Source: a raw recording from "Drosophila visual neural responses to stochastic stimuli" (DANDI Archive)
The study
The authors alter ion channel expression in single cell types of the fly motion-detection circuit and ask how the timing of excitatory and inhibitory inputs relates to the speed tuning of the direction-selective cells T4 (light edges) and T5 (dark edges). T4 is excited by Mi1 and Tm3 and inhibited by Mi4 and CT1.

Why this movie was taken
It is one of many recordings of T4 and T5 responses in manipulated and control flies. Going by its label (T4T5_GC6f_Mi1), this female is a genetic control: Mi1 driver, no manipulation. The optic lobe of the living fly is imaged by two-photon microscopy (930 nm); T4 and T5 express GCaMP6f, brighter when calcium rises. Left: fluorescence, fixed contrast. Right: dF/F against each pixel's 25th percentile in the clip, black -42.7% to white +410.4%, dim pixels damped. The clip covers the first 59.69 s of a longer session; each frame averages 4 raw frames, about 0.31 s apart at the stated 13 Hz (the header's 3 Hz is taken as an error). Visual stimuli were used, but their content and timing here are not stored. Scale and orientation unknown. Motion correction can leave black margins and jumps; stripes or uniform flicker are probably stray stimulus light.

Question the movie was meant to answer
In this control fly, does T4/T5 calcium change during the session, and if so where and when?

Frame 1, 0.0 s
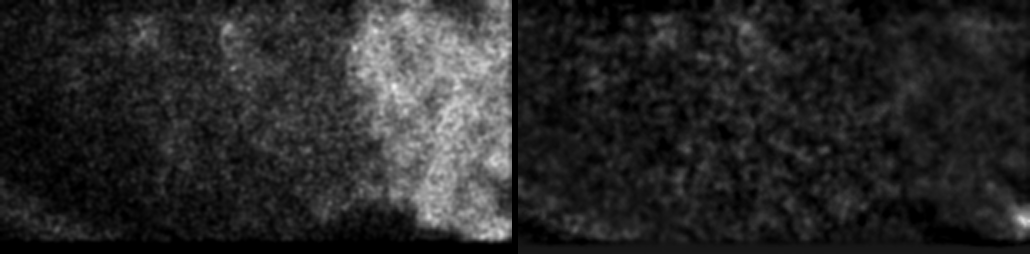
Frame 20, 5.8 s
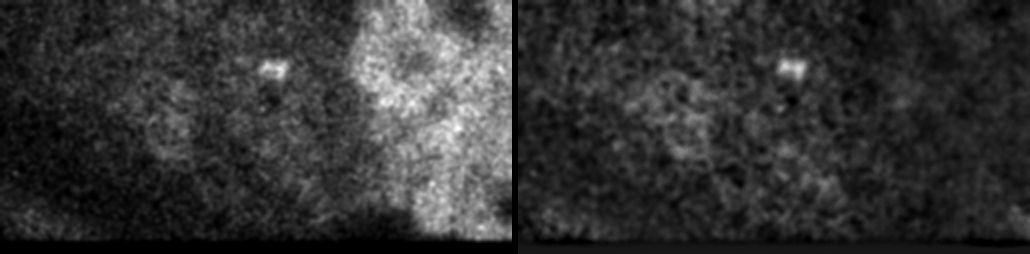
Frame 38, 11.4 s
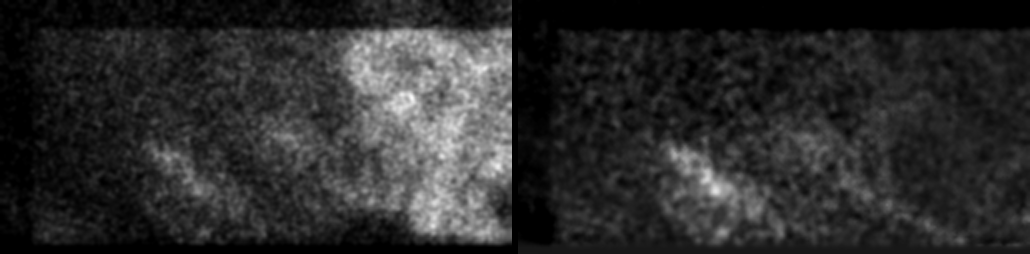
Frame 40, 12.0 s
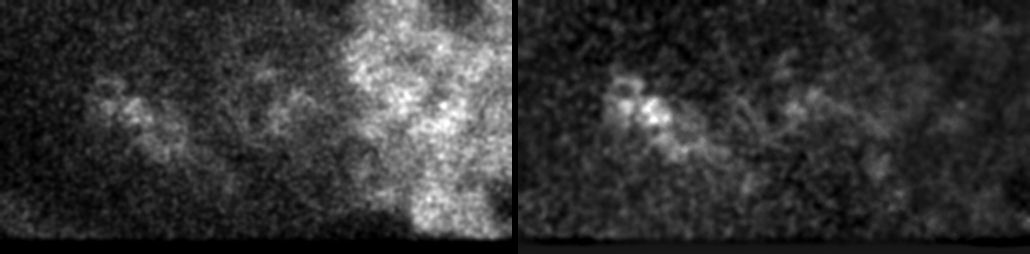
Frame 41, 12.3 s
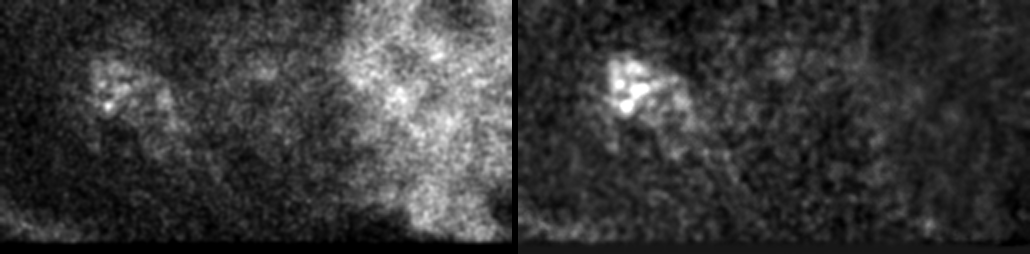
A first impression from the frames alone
Local T4/T5 calcium events cluster in the dark-screen intervals, and the bright-screen intervals are nearly silent. Seen: isolated groups light without a passage before 6.5 s, at 27.7-31.4 s and at 48.6-56.6 s. The field is close to rest at 14.5-22.2 s and 36.9-45.2 s. The notes found stray light low at 26-31 and 50-55 s and high at 14-21 and 36-41 s, so all three active intervals fall in the low-light state and both quiet ones in the high-light state. Noise from brighter stray light cannot hide events as strong as those at 5.8, 30.5 or 55.4 s. Known: several T5 inputs respond to light decrements, and OFF-sensitive Mi9 is thought to inhibit T4 in the dark. Inference: a dark field may raise tonic drive or visual gain, so that noise triggers single cells, probably mainly T5. Alternatively, an undocumented local stimulus ran only in the dark. The events fall at loosely similar phases of a roughly 24 s cycle (about 5-6, 28-30.5, 53-55.5 s), which keeps the stimulus explanation open.

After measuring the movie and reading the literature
One fly's motion cells fire between stimuli
In one fly, small groups of motion-detecting cells lit up between stimuli in three chosen dark spells and not in two bright ones, but a timing test could not exclude chance and none of five other flies repeated it.

T4 and T5 cells normally respond when an edge crosses their receptive field. Do small groups in this control fly also light up without a passing edge, and only while the screen is dark?

The tests that count against this come first. When light state was defined from four other flies instead of chosen windows, this fly's activity was 0.707% of pixels in dark and 0.152% in bright, but a circular-shift test gave p = 0.135. With about two and a half cycles the link to light is not established even in this fly. And 0 of 5 other flies repeat it: together they hold 5 merged groups in dark and 14 in bright. A stimulus log, behaviour and the rest of the session, which the claim also needs, were not available.

What is seen is still clear. In the named windows there are 14 merged groups in three dark intervals and none in two bright ones, and the contrast holds at four thresholds. The groups are visible by eye. Implanted events of 100% dF/F are recovered about equally in dark and bright (75% and 70%), but weaker ones of 60% are missed in both, so only strong bright-state events are ruled out. One spot in the bright right-hand area stays high in the second bright interval.

The processing is unlikely to have made the main events: they last several averaged frames, survive re-registration, and use raw-like intensity rather than the dF/F panel. Averaging four frames can hide brief events. The 60 s excerpt is the real weakness, since it could make a chance arrangement look regular. The last dark interval is also displaced relative to the bright ones.

A hidden stimulus remains possible. The second and third dark intervals share active sites (map correlation 0.42) with a lag peak at 24.0 s, near the 24.3 s cycle, but the first does not match. A same-label fly, rec_15982888, has a strong paired group at 26-31 s too, but is quiet in the third dark interval and active in bright.

The mechanism is untested. The nearest paper opened, PMC11450186, finds that the T5 input Tm9 is enhanced at low luminance while T4/T5 contrast responses are nearly luminance-invariant. PMC8891015 reports that T4 is shunted by glutamate in the dark, which argues against more T4 firing. The source paper could not be opened, and the record does not mention the pattern. What is left is a description of one fly, with low interest.

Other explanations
1. A dark field generally raises T4/T5 drive or gain (first reader). For: 14 against 0 merged groups here. Against: 0 of 5 other flies, p = 0.135 here; reported shunting of T4 by glutamate in the dark and near luminance-invariant T4/T5 contrast responses. About 5% as a general rule, about 10% only in some flies.
2. Undocumented local stimulus, or a late part of the dark edge. For: shared light cycle; second and third dark maps correlate at 0.42, with frame-lag correlation peaking at 24.0 s (r 0.21) near the 24.3 s cycle; rec_15982888 has paired groups at 26-31 s, as here. Against: first dark interval does not match (map r 0.06, -0.15), broad lag peak, rec_15982888 nearly quiet at 50-55.5 s (0.15% of pixels), four flies with almost nothing. About 20%.
3. Brain motion, focus or registration. For: two mobile brains show the most inter-stimulus events; the last dark interval is displaced. Against: compact multi-frame events surviving re-registration; motion in the first two dark intervals like the bright ones. About 5%.
4. Noise masking bright events. Strong events: no, implants are found equally. Weak events (about 60% dF/F) would be missed in both states.
Figures are approximate.

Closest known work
Nearest, passages read: PMC11450186. Same: T4/T5 and T5 calcium imaging (GCaMP6f) at different luminances; T5 input Tm9 responds more at low luminance. Differs: stimulus-driven responses; no event rate on a static dark field in the passages read. 
PMC8891015, passages read: glutamate from Mi9 is active in the dark and shunts T4. Same topic, resting T4 in dark; differs in method, and argues against the first reader's T4 mechanism. 
PMC8371135, passages read: Tm9 calcium falls to light bars. Differs: evoked receptive fields. 
PMC10168698, abstract only: movement-linked brain activity, not T4/T5 specific. 
Left as new: only a single-fly description of groups active between passages, with no established link to light.

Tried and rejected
First motion script failed on a library argument, rerun as a check. A dark patch near responding tissue was contaminated by the responses; darkest pixels used instead. Drift removal could favour one state, so per-interval baselines were used on re-registered images. Frame motion against activity in the dark intervals: no positive link (r -0.17). A coarser detector gives pixels above threshold of 1.95, 3.40, 1.18% in dark and 0.49, 0.51% in bright here; for rec_15982888 0.96, 4.46, 0.15% against 2.36, 2.45%. Its strong second dark interval was weighed as a partial repeat and rejected because the third is quiet. The circular-shift test came out against a firm light link. Not possible here: the rest of the session, a stimulus log, behaviour, T4-only or T5-only imaging.

